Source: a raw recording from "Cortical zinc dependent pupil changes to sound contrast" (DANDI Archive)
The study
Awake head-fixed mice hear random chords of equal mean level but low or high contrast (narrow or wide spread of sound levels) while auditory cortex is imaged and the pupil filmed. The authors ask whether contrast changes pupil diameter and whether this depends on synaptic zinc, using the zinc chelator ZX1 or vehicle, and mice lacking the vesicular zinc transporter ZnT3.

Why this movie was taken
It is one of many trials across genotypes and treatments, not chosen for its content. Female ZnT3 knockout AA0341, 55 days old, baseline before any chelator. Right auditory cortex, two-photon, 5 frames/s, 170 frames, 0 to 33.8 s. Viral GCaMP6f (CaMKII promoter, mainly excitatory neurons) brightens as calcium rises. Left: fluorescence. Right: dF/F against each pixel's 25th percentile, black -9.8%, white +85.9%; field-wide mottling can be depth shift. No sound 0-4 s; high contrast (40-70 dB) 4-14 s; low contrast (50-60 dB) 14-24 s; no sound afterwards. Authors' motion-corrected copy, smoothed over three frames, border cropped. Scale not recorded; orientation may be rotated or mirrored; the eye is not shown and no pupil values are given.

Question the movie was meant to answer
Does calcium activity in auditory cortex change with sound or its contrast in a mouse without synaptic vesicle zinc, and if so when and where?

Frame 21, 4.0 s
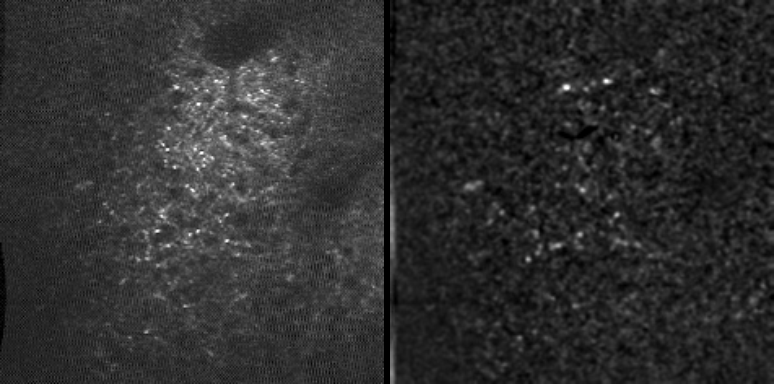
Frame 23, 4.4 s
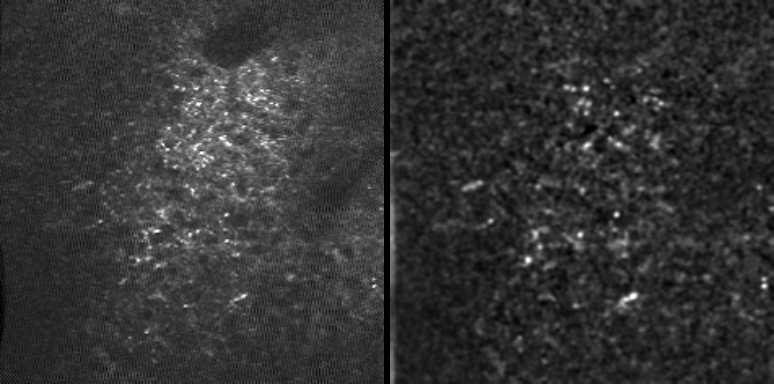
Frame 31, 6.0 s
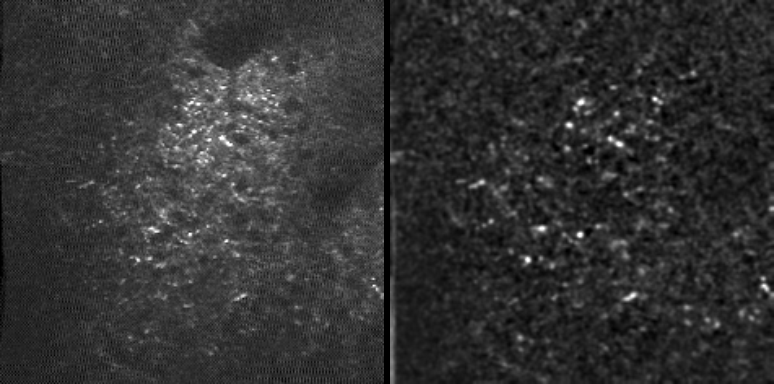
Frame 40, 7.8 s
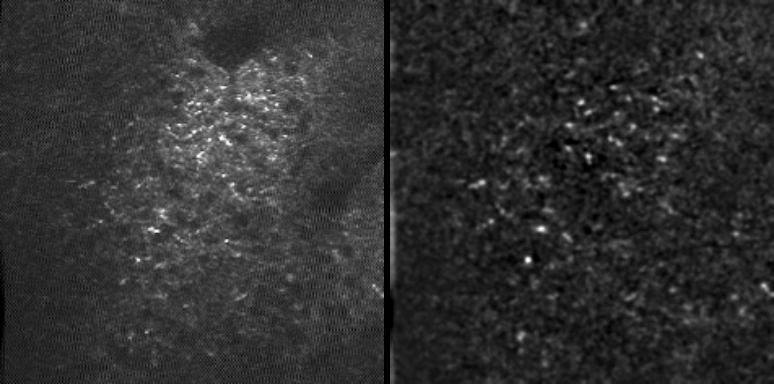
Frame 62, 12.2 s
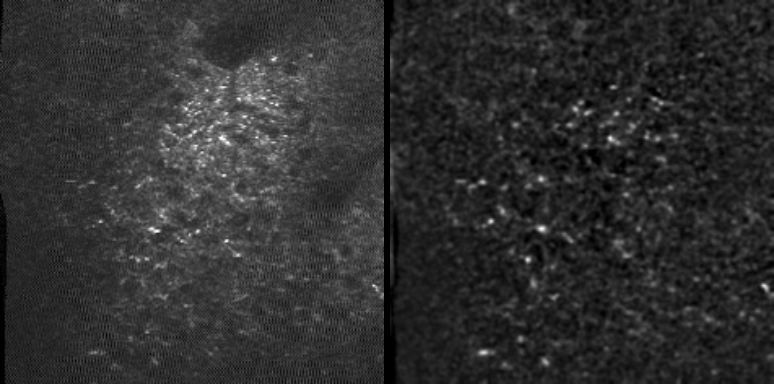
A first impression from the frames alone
The same beaded, curved chain seems to light up three times: in silence, in low contrast and after sound. Seen: at 2.8 s, 19.2 s and 26.0 s three beads appear at what look like the same three places, forming one curve. The notes treat these as unrelated chains. Between these times the chain is dim or incomplete. Inference: one bouton-bearing axon or dendritic segment may be invaded as a unit, with no link to sound. Depth motion is the main rival. The spot between the two persistent spots below the vessel is lit at 2.8 and 26.0 s but not at 19.2 s, and it is lit at 22.2-23.0 and 30.8 s without the full chain. A single plane position therefore does not obviously explain all three appearances.

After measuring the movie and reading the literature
Five scattered bright beads flash together
In the hearing part of one awake mouse's brain, five tiny bright beads, three in a curved row and two farther away, brightened together in three large episodes and several small ones; they may be swellings along one nerve fibre, but the fibre itself could not be seen.

What cannot be settled comes first. The dataset offers no z-stack, no unsmoothed trace and no second trial of this mouse, and a search for signal along the path between the three beads found none. That one process links them is therefore inference.

What is seen is solid. Auditory cortex of one awake ZnT3 knockout mouse is full of small fluorescent beads. Three, in a short curve, brighten in all three named episodes, at the same places to about one enlarged pixel, while the field moves by at most 0.2 px by a method that detects an imposed shift. Their traces correlate at 0.86-0.91. They also have smaller events at 10.4, 13.2 and 30.8 s and a late rise.

Two distant beads belong too. Chosen from one stretch of the movie, they are again the two best matches in the rest, in three of three splits (held-out r 0.87-0.95; any other bead at most 0.67). So 5 of 250 spots act as a unit in 3 of 3 large episodes. Beads toward the lower left, and one lying between two members, do not. The match is not perfect: 13-20% of each bead's variance is its own, and outside the large episodes and the last rise r is 0.36-0.75.

Depth motion is the reader's main rival. A field-wide mode steps when sound starts and returns after it ends, but explains 8% of the chain; large events occur on both sides of that step, and other beads predict the chain poorly (0.21, against 0.79 and 0.75 for control beads). Against this, a few other sites dip in all three episodes more than in 96% of random triplets, so a depth contribution cannot be ruled out without a z-match. Frame averaging and display scaling cannot have tied distant beads together; clipping touches one bead in two frames.

I favour one axon weaving through the plane, its swellings filling with calcium when it fires (about 0.70). A dendrite or several jointly driven fibres remain possible. Sound is not shown to drive or withhold the events: one large event comes before sound, none in high contrast, one in low contrast, one after.

Synchrony along one axon is expected: adjacent segments respond alike and most transients are shared along corticostriatal axons. Synchronous spot groups occur in 5 of 5 other movies, unverified as axons. The source paper could not be opened; its record concerns pupil and zinc. This is a real, ordinary example.

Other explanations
Probabilities with the axon reading (0.70) add to 1.

1. Parts of one dendrite, 0.12. Same synchrony expected. Against: widely scattered beads without shaft signal, though the shaft is also missing for the axon reading. Not excluded.

2. Several neurons or axons driven together, 0.12. Not excluded, as behaviour and pupil are missing. Against: best other bead reaches only 0.45-0.67 in held-out time while the two far beads reach 0.87-0.95; a shared state signal should recruit a graded crowd.

3. Depth motion, 0.05. For: a field-wide mode (PC1, 28% of bead variance) steps at sound onset and returns after offset; and some sites dip in all three episodes, the three deepest at -47.7, -39.2 and -37.4. A third-deepest dip this large occurs in 4% of random triplets. Such dips are what a depth change could give. Against: those sites follow the chain weakly (r -0.26 to -0.42) and two of them track PC1 more (-0.56, -0.71); PC1 explains 8% of the chain (5 PCs: about 10%); PC1 is +0.084, -0.050 and +0.103 at the three frames; frame similarity is -0.23, 0.28 and -0.21 (15-131 is at the 91st percentile for its lag, so those two may share a plane; 97 does not); other beads predict the chain at cross-validated r 0.21, against 0.79 and 0.75 for control beads. All are proxies for a z-match.

4. Chance or jitter, 0.01: 0 of 141 shifts gives a bead above 0.8.

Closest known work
Nearest: PMC10238096 (opened in passages). Two-photon GCaMP6s in cholinergic and noradrenergic axons of awake mouse cortex; segments of one axon respond alike and nearly all spikes are expected to invade adjacent segments. Differs: neuromodulatory axons, identified axons, mCherry motion control. Left as new here: only another example, in local CaMKII-labelled tissue of auditory cortex, with unproven continuity.

PMC12488484 (opened in passages): boutons on one corticostriatal axon share about 65-80% of transients, up to about 35% unique. Same: co-active en-passant boutons. Differs: striatum, motor task, visible axon, emphasis on heterogeneity.

PMC6664352 (opened in passages): review; axonal transients reflect spikes and can differ more than tenfold between boutons of one neuron.

PMC5614559 (opened in passages): thalamic boutons in auditory cortex, tuning maps; differs in axon source and question.

PMC5792425 (opened in passages): bouton size plasticity; activity measured in neurons.

PMC8918919 (opened): no match for the terms searched.

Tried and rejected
Rejected: in-plane jitter, with a synthetic-shift control; chance synchrony; circular choice of the far beads, tested in held-out time. Made unlikely, not excluded: depth or state mode.

Came out against my reading: no shaft between A, B and C; correlations drop outside the large events; dips at other sites in all three episodes, 4% of random triplets.

Narrowed: the reader's row to the lower-left spots.

Processing checks: single plane, so no projection over depth. The 1-2-1 average over frames lengthens events but cannot tie spots 215 px apart; shifted traces keep that smoothing. Traces came from the fluorescence panel, not the percentile-based change panel. Clipping touches only A, in 2 frames. The authors' motion correction was applied upstream and could not be undone. The clip is a whole trial, but only one.

Not pursued: the PC1 step at sound onset and offset in the main movie; the other movies' epoch means differ.

